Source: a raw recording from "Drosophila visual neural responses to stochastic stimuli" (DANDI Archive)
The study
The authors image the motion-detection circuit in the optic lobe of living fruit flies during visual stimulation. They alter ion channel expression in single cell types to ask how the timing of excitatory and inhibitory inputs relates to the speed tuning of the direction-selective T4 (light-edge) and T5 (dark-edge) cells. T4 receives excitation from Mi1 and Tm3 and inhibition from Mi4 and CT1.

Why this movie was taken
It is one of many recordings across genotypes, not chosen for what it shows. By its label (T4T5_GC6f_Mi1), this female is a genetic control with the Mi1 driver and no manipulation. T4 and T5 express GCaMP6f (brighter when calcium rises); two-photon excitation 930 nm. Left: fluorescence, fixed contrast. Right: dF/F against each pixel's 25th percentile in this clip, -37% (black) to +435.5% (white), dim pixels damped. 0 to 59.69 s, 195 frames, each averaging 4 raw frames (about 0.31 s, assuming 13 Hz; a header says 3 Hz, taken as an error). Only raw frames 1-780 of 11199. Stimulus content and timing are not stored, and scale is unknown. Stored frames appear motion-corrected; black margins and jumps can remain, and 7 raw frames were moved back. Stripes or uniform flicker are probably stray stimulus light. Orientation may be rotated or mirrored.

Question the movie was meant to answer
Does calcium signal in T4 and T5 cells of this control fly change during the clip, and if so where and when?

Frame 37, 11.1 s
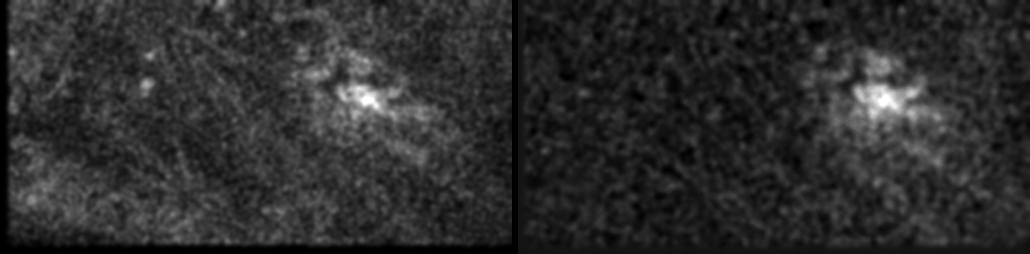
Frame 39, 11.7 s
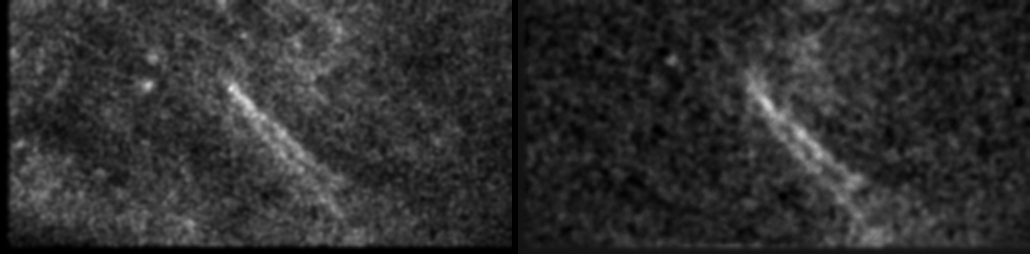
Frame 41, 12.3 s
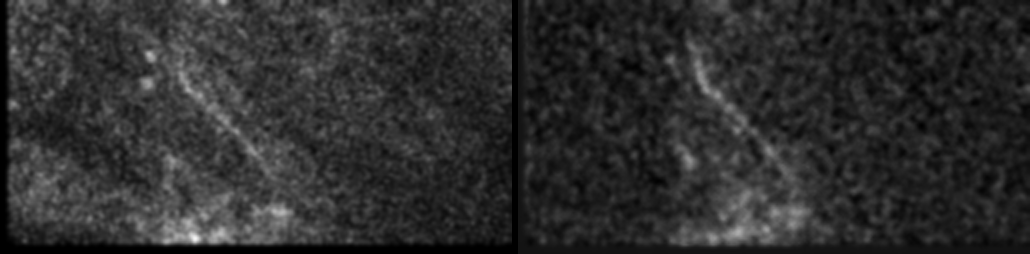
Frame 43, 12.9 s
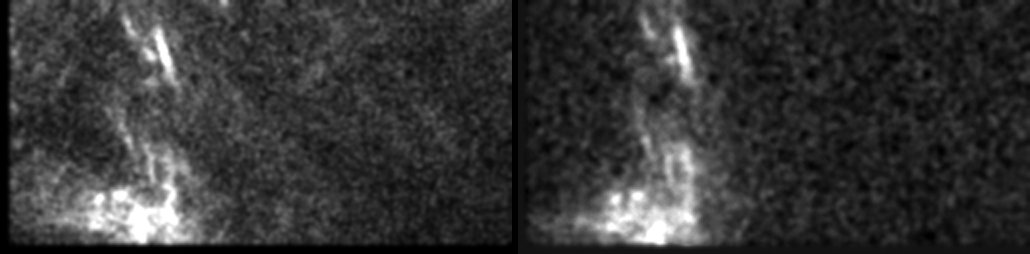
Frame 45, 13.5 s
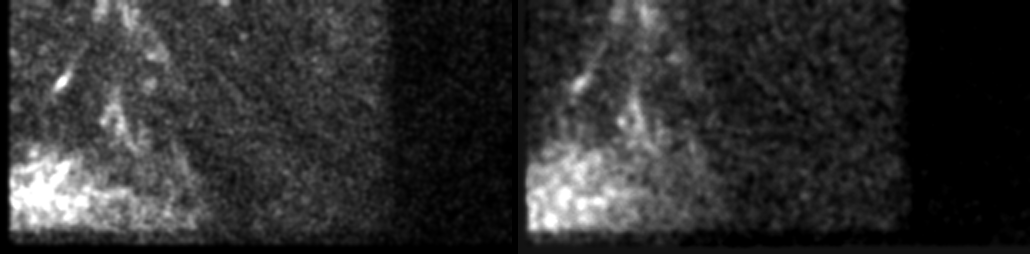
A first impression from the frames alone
The forward and reverse sweeps are mirror images in time, consistent with one constant-speed edge in equal stimulus slots of about 12 s. The first and last strong responses start 48 s apart (10.8 and 58.8 s) and pass through the same structures. If 48 s holds four equal slots, which is a guess, the reverse sweep lies 24 s after the forward one. With that offset removed, forward plus reverse times for three sites are nearly constant. The far arbors fire at about 11.0 and 10.4 s, the paired neurites at 11.7 and 9.8 s, and the dense neuropil beside the margin at about 13.3 and 8.1 s, giving sums of about 21.3-21.5 s, within one or two frames. An edge crossing one retinotopic map at the same speed both ways, with equal response lag, gives this result. It argues against spontaneous waves or tissue drift, and could recover part of the missing stimulus timing. The constant sum supports equal speeds whatever the slot length; only the 12 s value depends on the slot assumption.

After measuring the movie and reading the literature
Light edges likely sweep fly's motion map both ways
In this one control fly, motion-detecting neurons light up in sequence across the tissue and about 20 s later in reverse order with nearly mirrored timing, probably because a bright edge crossed the screen one way and later back at a similar speed.

First, what could not be tested. There is no stimulus log, the paper could not be opened, and only the first 60 s was available. The full-recording regression the reader proposed was therefore not run. The claim rests on one forward and one reverse sweep in one fly.

T4 and T5 cells are laid out retinotopically, so an edge crossing the visual field should light up tissue in order, and its return in reverse. That is seen here: far arbors, oblique neurites, dense neuropil over frames 36-49, and the opposite over frames 104-114. Over 1253 blocks the two times correlate at -0.95. Their sum varies by 0.28 s, under one frame. The onset slope is -0.92, and its interval (-0.96 to -0.88) excludes -1. With background subtracted, centroid slope is -0.95 (-1.01 to -0.89), and strong blocks give -0.99 to -1.00 by onset. Halves of the field differ, -0.81 and -1.09. So mirror order is firm and equal speed holds within about 10-15%. Constant speed within a sweep is not shown.

The cycle is 48 s in this fly and in four of five others against a phase-scrambled null, on one repeat each; 15983419 fails (p 0.10). Mirrored timing is clean in only one of five other flies, 15982289, with few blocks. It appears in 15983366 only in a region I chose by eye, is mixed in 15982320, and is absent in 15983014. Different planes and overlapping directional responses may explain this, but that is untested.

The 12 s slots get independent, approximate support from stray light. It goes low, high, low, high, low clearly in three of six flies, including a strip outside tissue. Transitions fall 10.5-13.5 s apart; one fit gave unequal gaps of 15.0, 9.2 and 12.6 s. Brightening accompanies the strong sweeps and dimming the weak ones. Light edge, dark edge, then both reversed is the likely order; T4 identity is inferred.

Could processing produce it? Averaging four frames limits timing to 0.31 s and could shift slopes slightly. Motion correction jumps at frames 45-46. The change panel's baseline covers the same clip. None of these can create opposite orders: raw and change panels agree, and a quiet-window control gives 0 blocks.

The nearest opened paper, PMC8769539, already uses moving ON and OFF edges and converts response times to retinotopic positions. What remains is recovered metadata for an archive without stimulus logs, not new biology.

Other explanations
1. Spontaneous travelling wave. Against: shared clock times, 48 s recurrence in 5 of 6 flies, light steps outside tissue. About 1%.

2. Tissue drift or focus change. Against: landmarks stay put while structures light in turn, pattern repeats at r=0.89. A jump at frames 45-46 may distort late forward times. About 1% as the cause of the sweeps.

3. Opposite edges with unequal speed or lag. For: onset slope -0.92 with CI excluding -1, and -0.81 in the left half. Against: background-subtracted CI -1.01 to -0.89, strong blocks -0.99 to -1.00. Fixed map and equal stimulus speeds are the simpler case. About 15% for a real difference above 10% in speed or lag.

4. Moving bars or gratings. Against: light stays high for seconds between sweeps, then falls. About 5%.

5. One edge type in four directions. Against: alternating rises and falls of light, and the second sweep running in the forward direction. About 8%.

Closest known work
Nearest: PMC8769539 (opened; Henning et al. 2022). Same: GCaMP6f in T4/T5, ON and OFF edges at one fixed speed (20 deg/s) in several directions, retinotopic organisation, response times turned into receptive-field positions after a common lag correction. Differs: pseudo-random directions, axon terminals, no forward-versus-reverse time regression in the passages read. What is left as new: only the recovered timing of this archive's unlogged stimulus.

PMC10522332 (opened). Same: 930 nm, 6-13 Hz, screens spanning 270 degrees, T4- and T5-dominant regions separated by light versus dark edges. Differs: no sweep timing in the passages read; it says filters blocked stimulus light, whereas here some leaks.

PMC5582866 (opened; Haag et al. 2017). Same: ON and OFF edges, retinotopic columns. Differs: selectivity strength, not timing.

PMC5047565 (opened). Same: topographic T4/T5 terminal maps for opposite directions. Differs: gratings, response area rather than timing.

PMC8371135 and PMC13211874 were also opened; T5 inputs and C2/C3 feedback, not sweep timing.

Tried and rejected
Centroid or peak timing as an exact test of slope -1: rejected, biased on the synthetic.

Mirror regression over the whole field in other flies: failed in 15983366 (r -0.06, -0.24) and 15983014 (-0.34, +0.15), gave opposite signs by window in 15982320 (+0.33, -0.61), too few blocks in 15983419.

My earlier count of two repeating flies relied on a hand-chosen box in 15983366; now reduced to one.

Darkest pixels as a light meter in the main movie: contaminated by neural signal.

Logistic ramp fits in 15982289 tissue: centres 10.1, 25.1, 34.4, 46.9 s, gaps 15.0, 9.2, 12.6 s, i.e. not equal slots; mixed with neural response, not relied on.

Not possible here: regression over all 11199 raw frames, stimulus logs, the paper's Methods.

